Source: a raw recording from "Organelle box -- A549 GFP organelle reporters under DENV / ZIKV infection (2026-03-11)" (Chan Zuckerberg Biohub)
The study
Live A549 human lung adenocarcinoma cells, each well carrying one GFP-tagged organelle marker, were imaged in 3D every 6 h in two uninfected wells, a Dengue-virus well and a Zika-virus well. The collection allows organelles to be compared across these conditions.

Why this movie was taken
It is one of 9 Dengue fields with this marker (well C2), not chosen for what it shows; fields of one well may overlap and are not independent replicates. Left: GFP-tagged LAMP1, a lysosome marker, as a maximum projection that may not span the whole cell depth. Right: label-free phase of the same field, one plane, reconstructed from brightfield. There are 4 frames, at 0, 6, 12 and 18 h after the first; filming began a few hours after virus was added, exact delay and dose not given. Scale 0.353 µm per pixel. No channel reports which cells are infected. Fluorescence has fixed contrast and gamma 0.7, and the brightest parts can saturate; bleaching, drift and focus are not corrected. Cells can move, divide or detach unseen between frames.

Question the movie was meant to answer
Over 18 h in a Dengue-infected well, do the amount, brightness or distribution of LAMP1 signal and the number, shape or state of the cells change, and does any change differ from that in uninfected or Zika wells?

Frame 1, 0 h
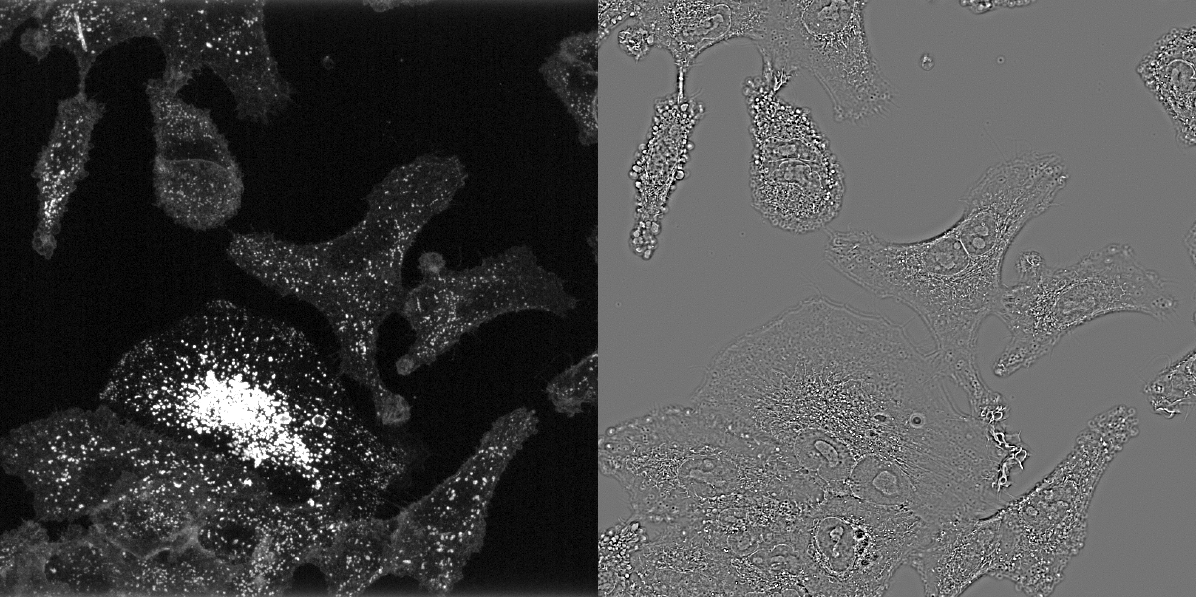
LAMP1 is a heavily glycosylated membrane protein of late endosomes and lysosomes, the acidic compartments where cells degrade endocytosed and autophagic cargo. Kinesins carry these organelles outward along microtubules and dynein draws them toward the nucleus, so their positions reflect transport and nutrient state. In other work, Dengue virus enters by endocytosis, fuses in late endosomes (PMC2951369), then replicates on remodelled ER and alters autophagy (PMC3185800). The experiment asks whether that leaves a mark on the lysosomes or on cell survival.

At this start, hours after virus addition, most A549 cells are spread and adherent, with discrete LAMP1 puncta scattered through the cytoplasm over a faint haze, probably tagged protein at the surface or in transit. One very large, flat cell differs sharply. Its lysosomes crowd into a saturated mass beside two large nuclei, about 20 µm across, while finer puncta reach its outer rim. Two swollen vesicles, the clearer about 5 µm wide, show LAMP1 as a ring around a dim lumen. Its size, paired nuclei and lysosome load suggest a binucleate, perhaps senescent-like cell, though higher reporter expression could add to the brightness. The branched cell above it also holds two abutting nuclei. Near the upper edge, a narrow cell with a beaded, granular margin looks retracted and possibly stressed; the oval granular body beside it is two apposed cells, split by a LAMP1-lined border. None of this identifies infected cells; such variation may predate the virus.

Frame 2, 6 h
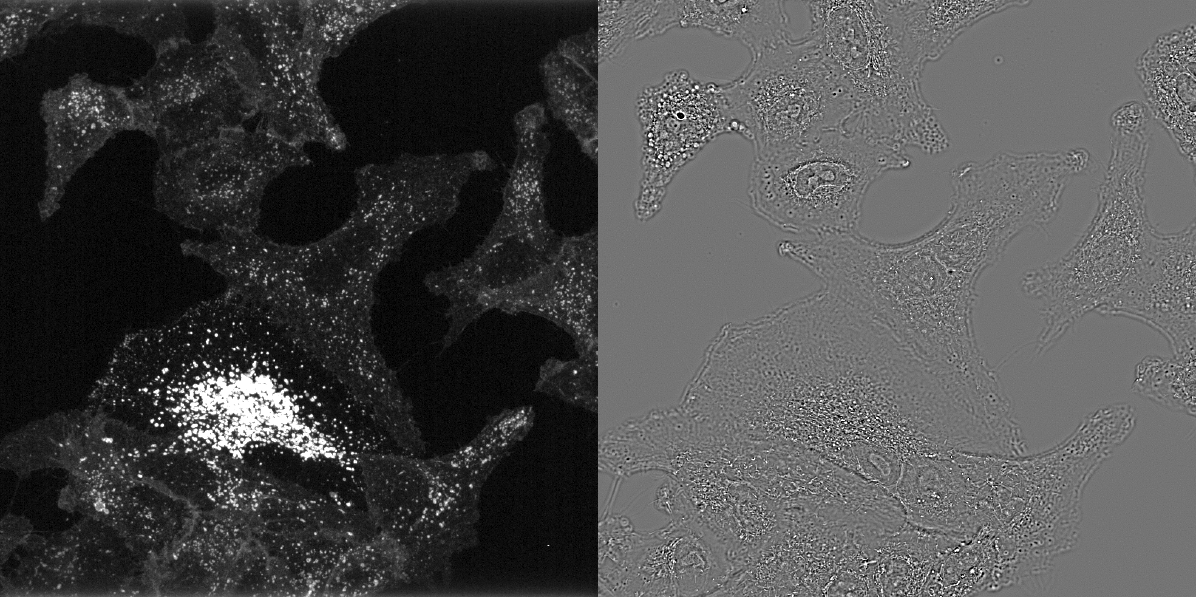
The cells are behaving as a healthy, motile epithelial line: over 6 h they spread and crawl into open space, with no clear sign of death. The branched cell above the giant one has broadened and now lies along, perhaps over, its flank, and its two nuclei remain side by side. The oval granular pair near the top has separated and flattened into two cells, each with its own nucleus, the lower one showing clear nucleoli. The narrow beaded cell, if it is the same one, is now broader but still vesicle-rich, so its earlier retraction was probably reversible.

The giant cell keeps its lysosomes packed against the nuclear region. They skirt a dark oval almost 40 µm long, which holds both nuclei, and fine puncta still reach the rim. This suggests that inward, dynein-driven transport and anchoring outweigh dispersal without emptying the periphery. The two swollen ring-shaped vesicles are no longer distinguishable; they may have shrunk, fused or been hidden in the mass, whose saturation prevents judging total LAMP1. Puncta elsewhere remain scattered, somewhat fainter in the branched cell, which thinning, focus or bleaching could explain. Nothing here is specific to Dengue.

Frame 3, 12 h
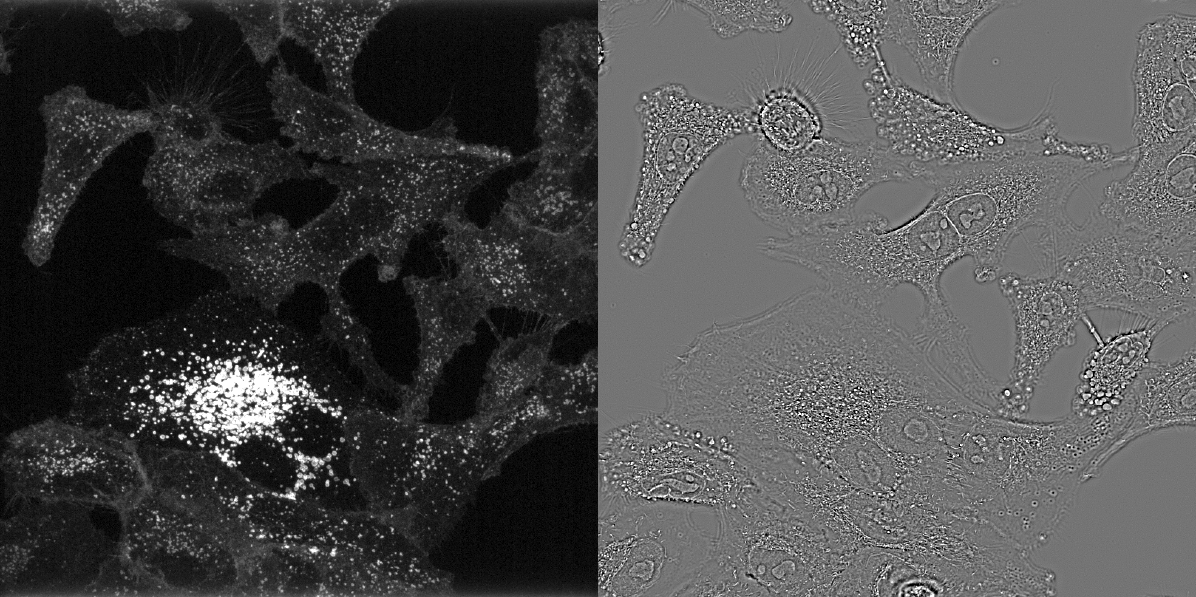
The giant cell's interior has turned: its two nuclei, recognisable by the same nucleoli as before, have pivoted about each other by roughly 55°, and lysosomes now lie beside, between and around them. One lysosome population enclosing both nuclei strengthens the reading of a single binucleate cell, which points to failed cytokinesis or fusion before filming. The outer lamella has lost about half its puncta, so lysosomes were probably drawn inward or their small peripheral members dimmed below detection. At the edge of the mass many vesicles resolve as small discs or rings, near 2 µm wide. They are not the 5 µm vesicles of the start, and as the saturated area has shrunk by over a third, better-resolved lumens explain them as well as swelling does.

Around it, cells are remodelling their adhesions. The branched cell has drawn back from the giant cell's flank, leaving a narrow tail and gaps; its two nuclei are the pair it has held since the start, with no sign of an intervening division. Near the top, a cell has rounded up with radiating retraction fibres, as in mitosis, though chromosomes are not resolved. Two others, one at upper middle and one at right, are contracted with vesicle-studded margins; the right-hand one keeps a nucleus with several nucleoli, so it is in interphase and possibly stressed or partly detached. Elsewhere LAMP1 puncta remain scattered and slightly dimmer, with no field-wide shift attributable to Dengue.

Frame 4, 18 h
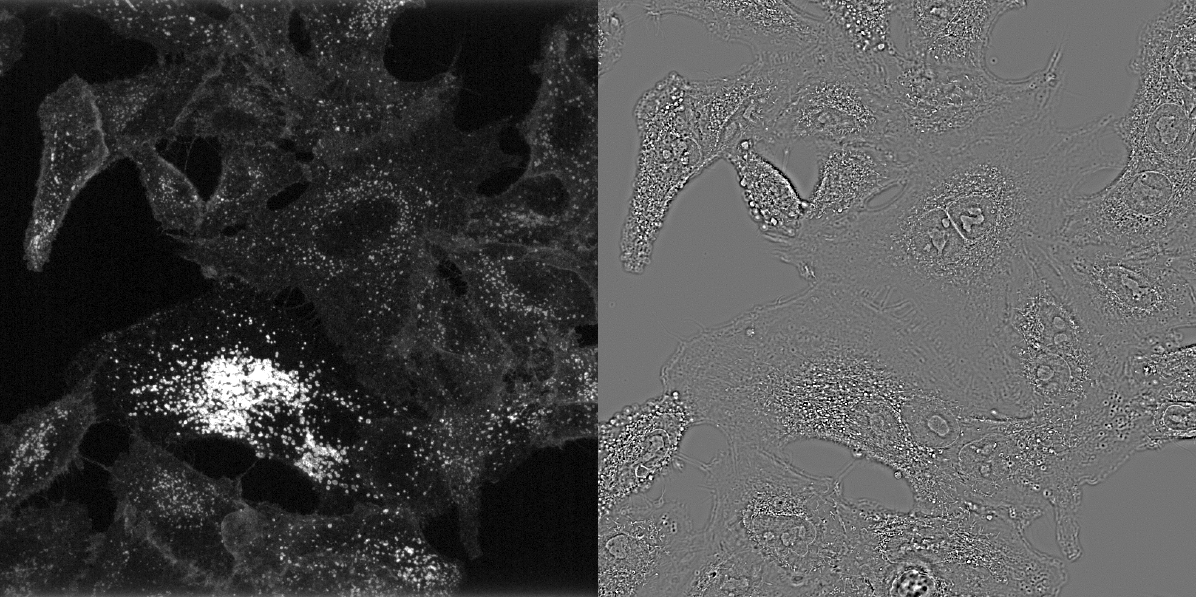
The cells below the giant cell have pulled away from it. The concave gap left behind is empty in phase and crossed by a thin strand, so these new LAMP1-free ovals are bare substrate, not nuclei. Both nuclei stay within the giant cell. As its margin and nuclei shifted again, its lysosomes settled into a main mass and a smaller cluster beyond the nuclei, which grew from the group already there. Many still look like small discs or rings. The saturated area is less than half that at the start and the outer lamella stays sparse, so the compartment has been rearranged while its signal fell; bleaching, dilution or real loss cannot be separated.

The branched cell has respread broadly, nearly rejoining the giant cell. Its two nuclei share one lysosome-free centre ringed by puncta, with no LAMP1-lined border between them, so it is probably binucleate. The rounded cell near the top is gone, with spread or spindle cells in its place, consistent with completed mitosis or simple respreading. The contracted right-hand cell cannot be followed: flat cells cover its place, but a compact, vesicle-margined cell now sits just beyond, so it may have respread or moved.

Over 18 h, the cells keep remodelling and fill more of the field without widespread death or a clear field-wide redistribution of lysosomes; any Dengue effect needs the control wells.

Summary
Lysosomes move outward on kinesins and inward on dynein, so LAMP1 maps both the compartment and its transport. At 0 h most A549 cells are spread, with scattered LAMP1 puncta, while one giant, flat, binucleate cell holds a saturated juxtanuclear mass and finer puncta out to its rim. By 6 h cells have spread and crawled, and an oval pair near the top has flattened into two cells. By 12 h the giant cell's nuclei have pivoted, lysosomes surround both, its outer lamella has lost about half its puncta, and many vesicles resolve as small rings. One cell has rounded on retraction fibres and two others are contracted. By 18 h neighbours have pulled away from the giant cell, leaving bare gaps, and its lysosomes form a main mass and a smaller cluster. The rounded cell is gone, with spread or spindle cells in its place. Adhesion remodelling dominates, while the giant cell's lysosome clustering persists.

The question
Cells cover about 60% of this field at 0 h and over 80% at 18 h, by spreading, division or immigration, with no widespread loss. Outside the giant cell, the contrast of LAMP1 puncta falls by about a fifth and their density by about a tenth. Neither change is specific to Dengue in the fields compared: coverage also rises in two uninfected fields, two Zika fields and a second Dengue field, and puncta contrast falls 14 to 24% in the uninfected and about 15% in the Zika fields. Bleaching, thinning and focus could explain a shared fall. Rounded and bead-margined cells occur in uninfected wells too. A compact, granular body near the lower edge at 12 and 18 h carries no distinct LAMP1 signal and could be a dying cell or remnant. Saturation hides total LAMP1 in the giant cell. Infected cells are unmarked and few fields were compared, so an effect confined to infected cells remains possible.

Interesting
1. The giant cell's lysosomes stay clustered from 0 to 18 h, far brighter than its neighbours'. An uninfected field holds a similar flat, binucleate cell with a bright juxtanuclear cluster, so this state does not need Dengue. Senescent cells of other lines enlarge their lysosomes and raise LAMP1 (PMC9577959), but polyploidy or reporter overexpression could also contribute. I am confident of the clustering, not the cause. Senescence staining, DNA content and endogenous LAMP1 antibody would separate these.

2. Between 6 and 12 h the giant cell's outer lamella loses about half its puncta, from about 210 to 110, and stays sparse. Starved cells of another line draw peripheral lysosomes inward (PMC12849086), so nutrient or contact signals could act here; dimming below detection is the main alternative. Small rings near 2 µm appear at the same time, but less saturation would also reveal lumens. Confidence is moderate for the loss and low for swelling. Unsaturated z-stacks every few minutes, with an mTORC1 readout, would test this.

3. Two cells are probably binucleate: the giant one and the branched one. Both show the same paired nuclei, with matching nucleoli, from 0 to 18 h, so any failed cytokinesis or fusion preceded filming. Confidence is high for the giant cell, whose lysosomes enclose both nuclei, and moderate for the branched one, which has no LAMP1-lined border between its nuclei. Nuclear and membrane labels, plus viral-antigen staining, would test origin and any link to infection.

